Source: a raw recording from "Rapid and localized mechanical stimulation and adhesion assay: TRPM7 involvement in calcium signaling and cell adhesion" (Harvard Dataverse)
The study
The authors vibrate the soft gel beside human umbilical vein endothelial cells (HUVECs) with a glass probe and record intracellular calcium. One series varies the gel coating; the other compares siRNA against the ion channel TRPM7 with non-targeting siRNA.

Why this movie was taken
It is one of many single-field recordings in the siRNA series, not chosen for what it shows. The cell received TRPM7 siRNA 2 days earlier and sits on fibronectin-coated 20 kPa polyacrylamide at 37 °C. Left: DIC. Right: same field, YPet/ECFP ratio of the Cameleon calcium sensor (higher = more calcium; blue ≤1.5, cyan 2.0, green 2.7, yellow 3.7, red ≥5). Brightness follows sensor fluorescence; colour in dim areas is unreliable. Widefield, 40x, about 0.4 µm per pixel (inferred). 38 unevenly spaced frames: every 30 s from 0 to 270 s, a pause for the stimulus, about every 5-12 s from 356 to 456 s, then every 30 s to 846 s. The stimulus (about 207 Hz, probe about 6 µm from the cell edge) falls between frames 10 and 11; neither it nor the probe position is recorded. Channels were smoothed and background-subtracted, with no bleach or drift correction.

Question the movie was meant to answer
Does calcium in a TRPM7-siRNA cell change after local vibration of the gel, and if so when, where and for how long?

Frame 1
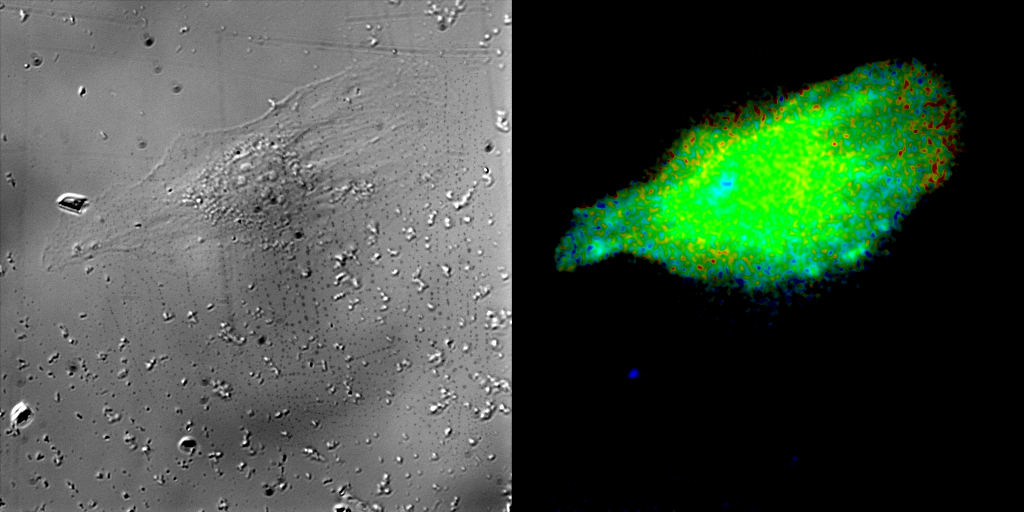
A single HUVEC lies spread on a fibronectin-coated gel, which its integrins should grip through focal adhesions coupled to contractile actin bundles. In endothelial cells, pumps keep cytosolic calcium near 100 nM, far below the levels outside the cell and in the endoplasmic reticulum, so opening plasma-membrane channels or store-release IP3 receptors raises it quickly. Gel vibration should pull on the adhesions and nearby membrane. TRPM7, a calcium- and magnesium-permeable channel fused to a kinase, is one candidate for turning that pull into calcium entry. Here siRNA should have lowered it, though how far in this cell is unknown; a response could come from residual TRPM7, other channels or stores.

Before any stimulus, the cell looks well attached and polarised, with a broad, thin lamella at one end and a narrow tail at the other. Organelles and vesicles crowd around the nuclear region, and fine striations, probably stress fibres, run toward the lamella. Cameleon reads a fairly even ratio of roughly 2.7-3 across the thick cell body, with no wave or hot spot, consistent with rest, although the ratio is uncalibrated. A small perinuclear patch reads lower, possibly from organelle autofluorescence or local sensor differences. The speckled extremes at the thin margins are weak-signal noise rather than calcium microdomains.

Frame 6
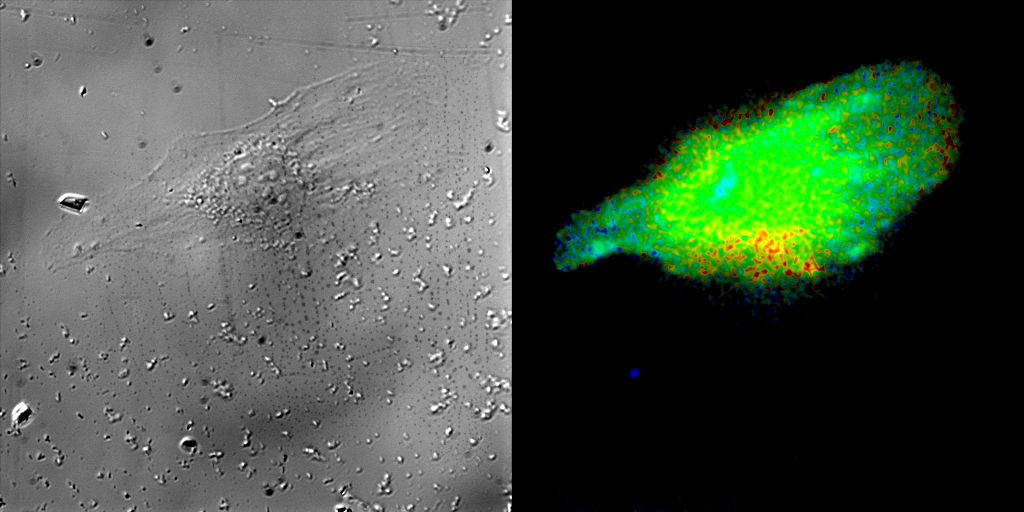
The cell is raising calcium by itself, before any vibration. Its resting ratio had eased by about 7% over the first two minutes; then, within one 30 s frame interval, Cameleon along one long flank of the cell body climbs from about 2.4 to 3.5 on average, near 4 at its core. The rise covers roughly 50 by 30 µm, about a tenth of the cell. The neighbouring cytoplasm rises slightly, while the tail and broad lamella stay near baseline. Two frames earlier, a patch about 20 µm across on the opposite flank, beside the perinuclear region, rose by about a fifth and was gone by the next frame, so it was at most a brief local event.

Unstimulated endothelial cells can produce local calcium signals. A puff reflects only a few clustered IP3 receptors opening together (PMC6127726), so a rise this broad would probably need many clusters recruited in turn, with pumps and buffers limiting its spread. Local entry through plasma-membrane channels is equally possible, and frames this far apart cannot show where the rise began. DIC shows no retraction or change of shape, arguing against movement as the cause. The low perinuclear patch persists, as a fixed local property would. A later rise must therefore be judged against spontaneous activity.

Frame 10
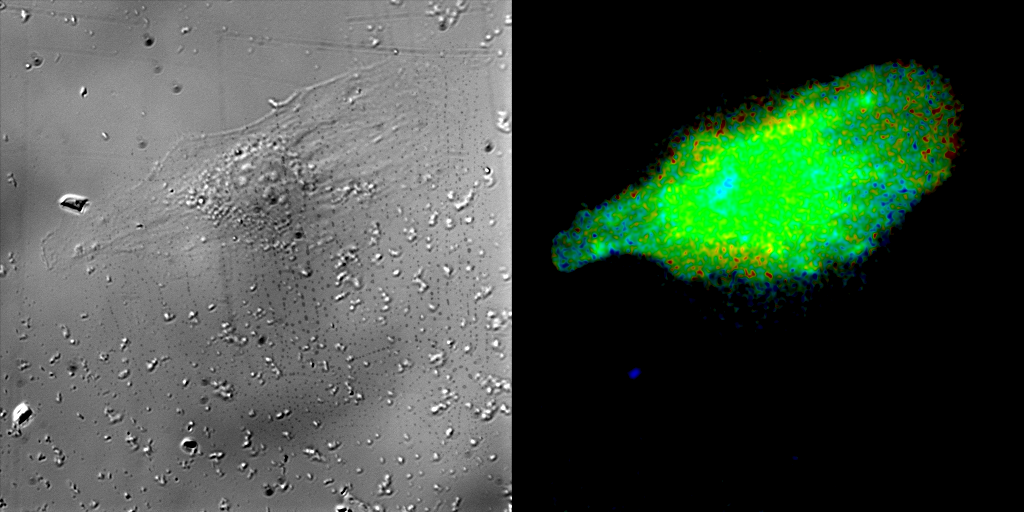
The cell has cleared most of its spontaneous calcium rise, but the active flank does not fully recover, and the signal never became a cell-wide wave. Cameleon's ratio there falls from about 3.5-3.8 to 2.8-3.1 in the next frame, then holds near that level for the remaining 90 s before vibration, roughly 15-25% above its level before the event. The sensor signal is dim, but the excess repeats in four successive frames while other margins stay flat, so some calcium probably lingers. A fast, local fall does not look like bleaching. The source channels probably closed partly while SERCA pumped calcium back into the ER and plasma-membrane pumps expelled it; a persistent small leak or entry near the flank would hold the remainder.

Calcium did not spread across the cell body, so neighbouring IP3 receptors were probably not excited enough to relay it. In the current frame, the last before vibration, the opposite flank toward the lamella reads modestly higher over about 15 µm, perhaps another small local event, but one frame cannot establish that. DIC shows no clear contraction, and the low perinuclear patch stays put. Most of the cell is back at its pre-stimulus baseline, but this flank goes into the stimulus already slightly raised.

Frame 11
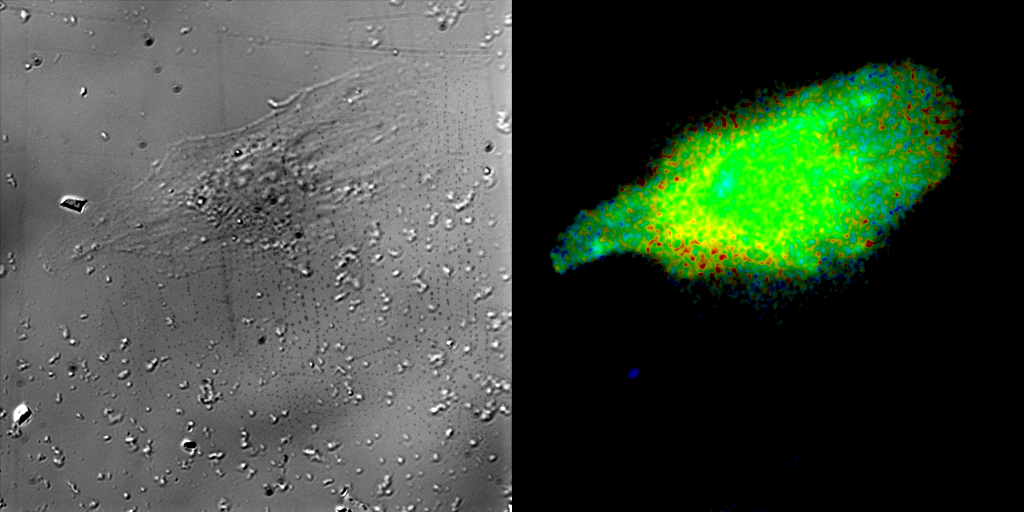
The cell shows a modest local calcium rise in the first image after vibration, probably its response to it. The tail-side cell body, where it narrows into the tail, and the adjoining part of the long flank climb by about 15% over the last pre-vibration frame, from 2.7 to 3.2 and from 3.0 to 3.4 on Cameleon. The clear rise spans roughly 45 by 35 µm, about a seventh of the cell. The base of the tail joins weakly; the outer lamella barely changes.

DIC supports a link with the stimulus. During the pause, particles on the gel shifted across a zone about 70 µm wide that abuts this flank, probably where the probe was set down, and the rise is largest near that zone and fades away from it. In untreated HUVECs vibrated in a similar way, local responses also sit nearest the probe and depend on calcium entry from outside (PMC3203865), so stretch-opened membrane channels fit here, with little amplification from ER stores. Yet the onset is unrecorded, a larger peak could have been missed, and this flank had fired spontaneously and was still slightly raised, so chance recurrence is not excluded. A faint thin margin beside the tail comes into clearer view, more likely because the gel or focus moved than through new protrusion.

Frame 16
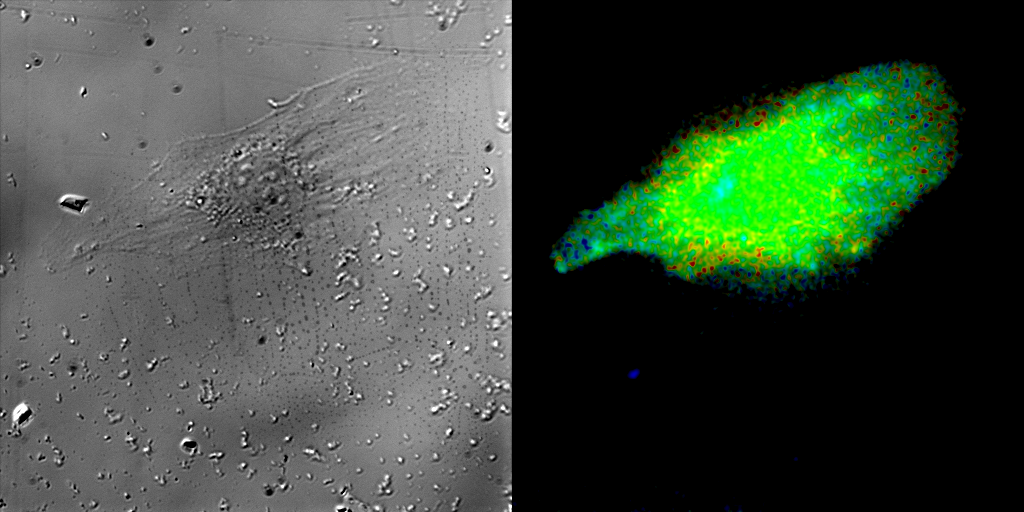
The cell clears the tail-side calcium rise quickly. Cameleon's ratio in the tail-side body falls from about 3.2 to 2.95 in 5 s and 2.84 in 12 s, and the adjoining flank is back at its pre-vibration level by then. SERCA and plasma-membrane pumps probably removed the calcium once its source closed. The outer lamella and the end of the tail never clearly join in, so the signal was not relayed through the ER into a wave. Mechanically triggered entry would fit a rise this brief beside the disturbed gel, though the larger spontaneous rise on this flank means chance is not excluded.

Clearance is not quite complete. The thick body stays about 5% above its pre-vibration level, and a small spot at the margin where body meets lamella reads 2.8-2.9 instead of 2.5. In the last two frames the middle of the long flank climbs again, from about 2.5 to 3.0, probably renewed local activity at the site that fired before vibration, although its signal is dim. DIC shows no contraction. A vibration response is likely but weak, and nothing here isolates TRPM7's role.

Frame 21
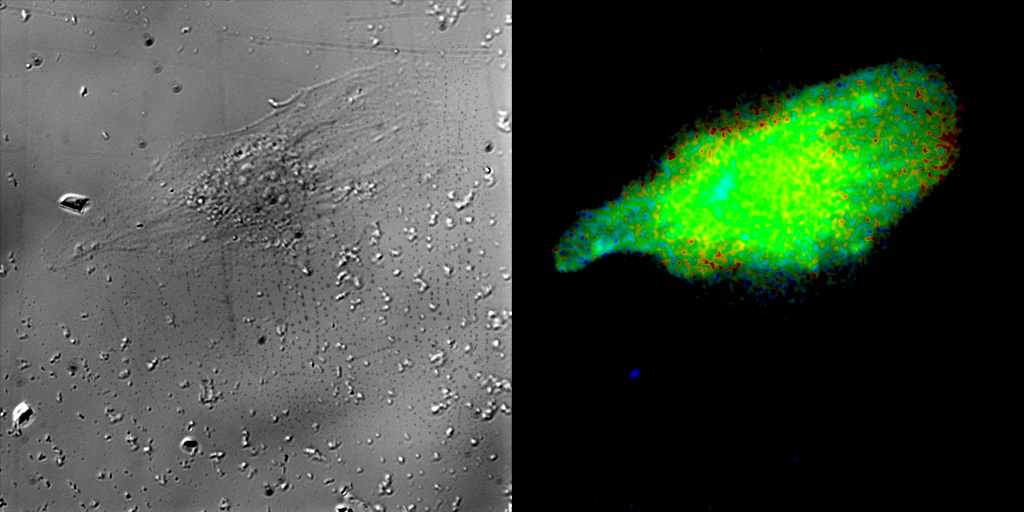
The cell makes no wave, but it is not quite at rest: calcium stays slightly raised through the body and flickers at two margins. These frames fall 39-67 s after the first post-vibration image, sampled every 6-8 s. Cameleon in the thick body averages about 2.8-2.95, some 7% above the frames before vibration. That matches its value at the very start of the recording, so the step is small and its cause uncertain, but DIC sharpness had recovered from the refocusing and the ratio had not fallen back. A slight excess of leak or entry over pumping would hold such a level.

The middle of the long flank reads 2.9-3.1 for the first three frames, then falls to about 2.6, supporting the renewed activity suggested there. Where body meets lamella, a small patch rises to about 3.0-3.2 over the same frames and falls to about 2.6, a weak release or entry event at a site quiet before vibration. The outer lamella margin also reads higher in the last two frames, but its signal is too dim to tell entry from noise. DIC shows no retraction. Lower TRPM7 could explain the lack of a large lasting response, but this one cell cannot show it.

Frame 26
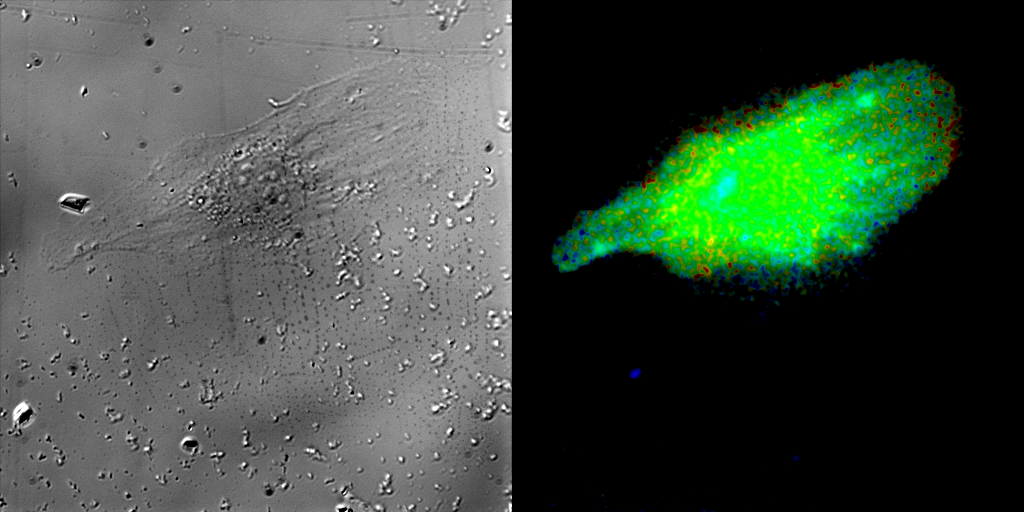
The cell fires the strongest calcium event of the recording, then clears it. Cameleon's ratio first edges up in a small patch at the margin where the cell body meets the lamella, a site that had flickered some 20-35 s earlier. It passes 4 there in the next frame, with parts at the display's ceiling of 5, then spreads over roughly 50 by 40 µm of adjoining body and lamella, nearly a fifth of the cell, fading inward to about 3.3. By the next frame it has nearly gone. These frames are in the fast sampling, so the rise took about 15 s and most of the fall under about 12 s.

Starting at the edge would fit membrane entry, but release from peripheral ER fits too, with diffusion or weak IP3-receptor relay carrying calcium inward. The tail and far side stay out, so clearance probably outpaced spread. It begins about 75 s after the first post-vibration image, with its core some 40 µm from the disturbed gel, which argues against direct channel gating. The pre-stimulus event rose by a similar factor, so this may be spontaneous; TRPM7's part stays unresolved.

In the current frame, 30 s after the last, the whole body has returned to about its pre-vibration ratio. The slight excess held since vibration has ended, so neither bleaching nor pump overshoot is needed to explain the fall.

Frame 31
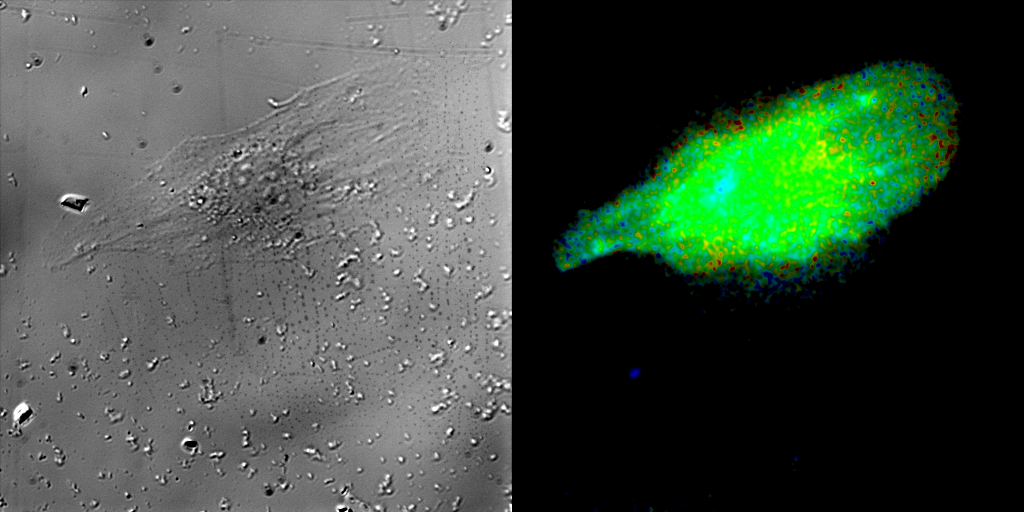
The cell stays quiet for most of this stretch, then shows what may be another small local calcium rise. Cameleon's ratio in the cell body eases to about 2.6-2.7, with the tail-side part losing its slight elevation, and creeps back. In the current frame, a patch about 20 by 10 µm on the body's lamella side, where striations fan out from the perinuclear region, reaches about 2.9 on average and 3.1 at its core, some 10-15% above the frames before. The tail and outer lamella do not clearly join in.

A regional rise argues against focus or bleaching alone. IP3-receptor release from ER near the nucleus would fit, but entry is not excluded, and one weak frame cannot establish an event. By the schedule it comes at 636 s, over four minutes after vibration, so spontaneous activity is the likelier source. Sampling here is every 30 s, so brief events could slip between frames. DIC shows no contraction, and TRPM7's role remains unresolved.

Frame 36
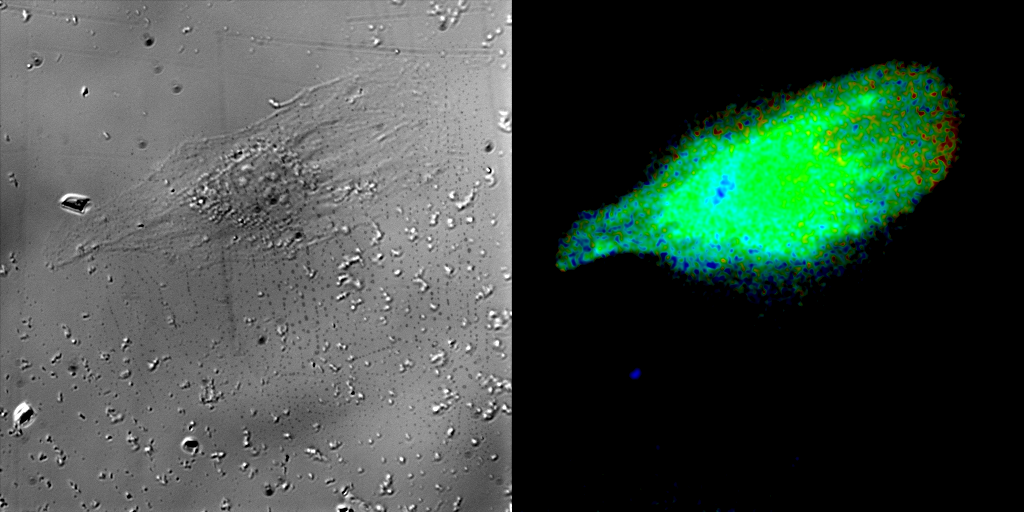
The cell has dropped the possible rise on the lamella side of its body. Cameleon there is back near 2.7 in the very next frame, about 30 s later, so this was at most a brief local release or entry event, and no wave follows.

The tail-side body and the flank joining it then lose ratio, mostly within about 90 s: the body falls from about 2.55 to 2.3 and the flank from 2.7 to 2.15, after which the level barely changes. The lamella side stays near 2.7, and the perinuclear patch dips only from about 2.1 to 1.9. A regional drop that stops is not what steady bleaching should give under evenly spaced imaging, and DIC shows no matching loss of focus. Pumps outpacing a reduced leak on this side could lower calcium this way, ending an excess this flank had held since early in the recording. Uneven background or a local change in sensor thickness remains possible, because body sensor brightness is at the display limit and cannot be used as a check.

DIC shows a well-spread cell without retraction, so adhesion appears intact. By the schedule it is now 786 s, about seven minutes after vibration. No sustained rise is visible, though 30 s sampling could miss brief ones, and this cannot be credited to TRPM7 loss.

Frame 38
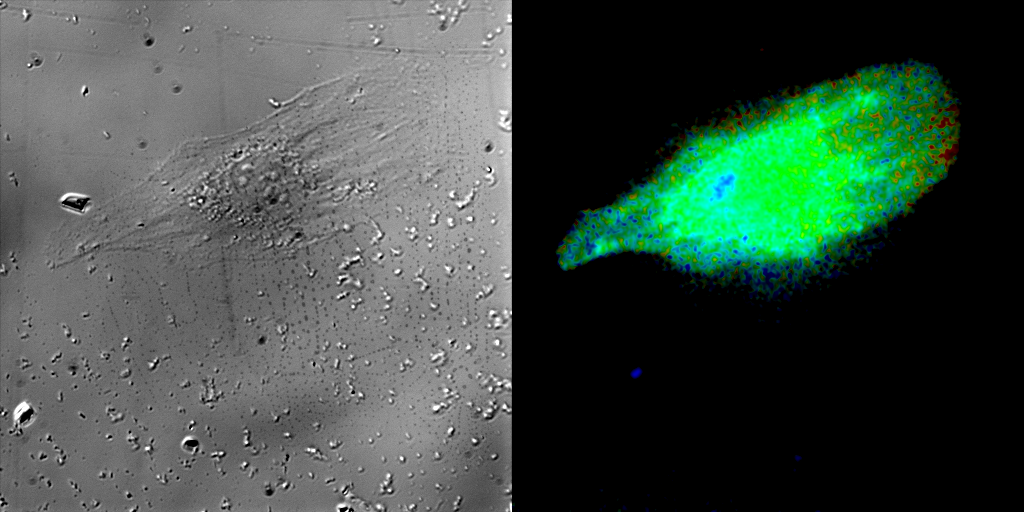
The cell ends the recording quiet, with no new local rise. Cameleon holds at about 2.5-2.7 in the centre and lamella side and near 2.2-2.3 toward the tail and along its flank, somewhat below the starting level there, and the low perinuclear patch persists. A faint increase where the body meets the lamella fades by the last frame, within the dim-signal flicker. The earlier tail-side sinking has stopped, so pumps and leak are probably balanced at a slightly lower level. DIC shows the cell still spread, without contraction.

Across the movie, this cell made brief, local calcium rises both before and after vibration, and none became a cell-wide wave. The modest rise in the first post-vibration image is the likely response, because it lay beside the gel disturbed during the pause; its onset went unrecorded. The stronger edge event came more than a minute later and farther from that zone, so spontaneous store release or channel entry may explain it. A weak local response would fit reduced TRPM7, but other cells in the same series, with and without TRPM7 siRNA, also answered locally, so this one cannot show it.

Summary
This HUVEC is anchored to its gel, probably through focal adhesions and stress fibres, and keeps cytosolic calcium low by pumping it into the ER and out of the cell. Cameleon reports a resting ratio of about 2.6-2.9 in the thick body, interrupted by local rises. These times follow the stated schedule; where a movie label differs, it is in brackets.

Before vibration, one flank of the body rose from about 2.4 to 3.5-4 at 150 s [114 s]; most of this was gone by the next frame, but the flank stayed about 15-25% raised until the pause. The first post-vibration image, at 356 s [229 s], showed a rise of about 15% in the tail-side body and adjoining flank, mostly cleared within 12 s. The body then stayed about 7% above its pre-vibration level, with flickers at two margins, until about 456 s [549 s]. The strongest event began at one of these, where body meets lamella, at 430 s [480 s], passed 4 and had nearly cleared by 456 s. A weak possible rise came at 636 s [686 s]. The tail side then fell between about 666 and 756 s and levelled off. No event became a cell-wide wave, and the cell did not visibly contract.

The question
Partly. Calcium probably did respond to vibration, weakly and locally. The rise at 356 s [229 s] lay beside a zone about 70 µm wide where particles on the gel were displaced during the pause, the likely probe site, and was largest near it. It was brief, about a seventh of the cell clearly took part, and ER amplification was probably slight. Its onset and true peak were missed, and the same flank had risen more strongly by itself at 150 s, so chance is not excluded. The edge event at 430-456 s was strong and well sampled but began about 75 s after the first post-vibration image, with its core some 40 µm from that zone; it may be spontaneous.

In an earlier study with a similar device, 80% of untreated HUVECs responded over the whole cell and 20% only near the probe, and the response needed calcium entry (PMC3203865). In human mesenchymal stem cells, TRPM7 siRNA reduced force-induced entry and ER release (PMC4337650). A small, local response therefore fits TRPM7 loss but does not show it. Of two non-targeting cells in this series, one rose throughout and one only locally and briefly; of three other TRPM7-siRNA cells, one rose throughout, one locally and one hardly at all. Responses overlap, and knockdown was not measured here.

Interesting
1. Local rises began at different sites and never crossed the cell. They covered tens of micrometres, so each probably recruits many IP3-receptor clusters or a broad stretch of membrane channels, with relay failing beyond. I am confident of the two strong events, not of the mechanism. Fast unstimulated imaging, then calcium-free medium or IP3-receptor block, would separate entry from release.

2. The thick body ran about 7% higher from 375 to 430 s than from 60 to 270 s, and returned after 456 s. This could be a small, broad after-effect of vibration. Confidence is low: the first frame was nearly as high, and the plateau coincides with the faster imaging. Focus is an unlikely cause, since DIC sharpness had recovered. Sham-stimulated cells imaged on the same schedule would test it.

3. The late fall was confined to the tail side, including the flank that was most active earlier, and stopped. Bleaching should continue and spread, so an excess of calcium there may have ended; uneven background or sensor thickness could mimic it. Confidence is low to moderate. Unsaturated sensor intensities and ionomycin calibration would help, and would also show whether the steadily low perinuclear patch is autofluorescence.

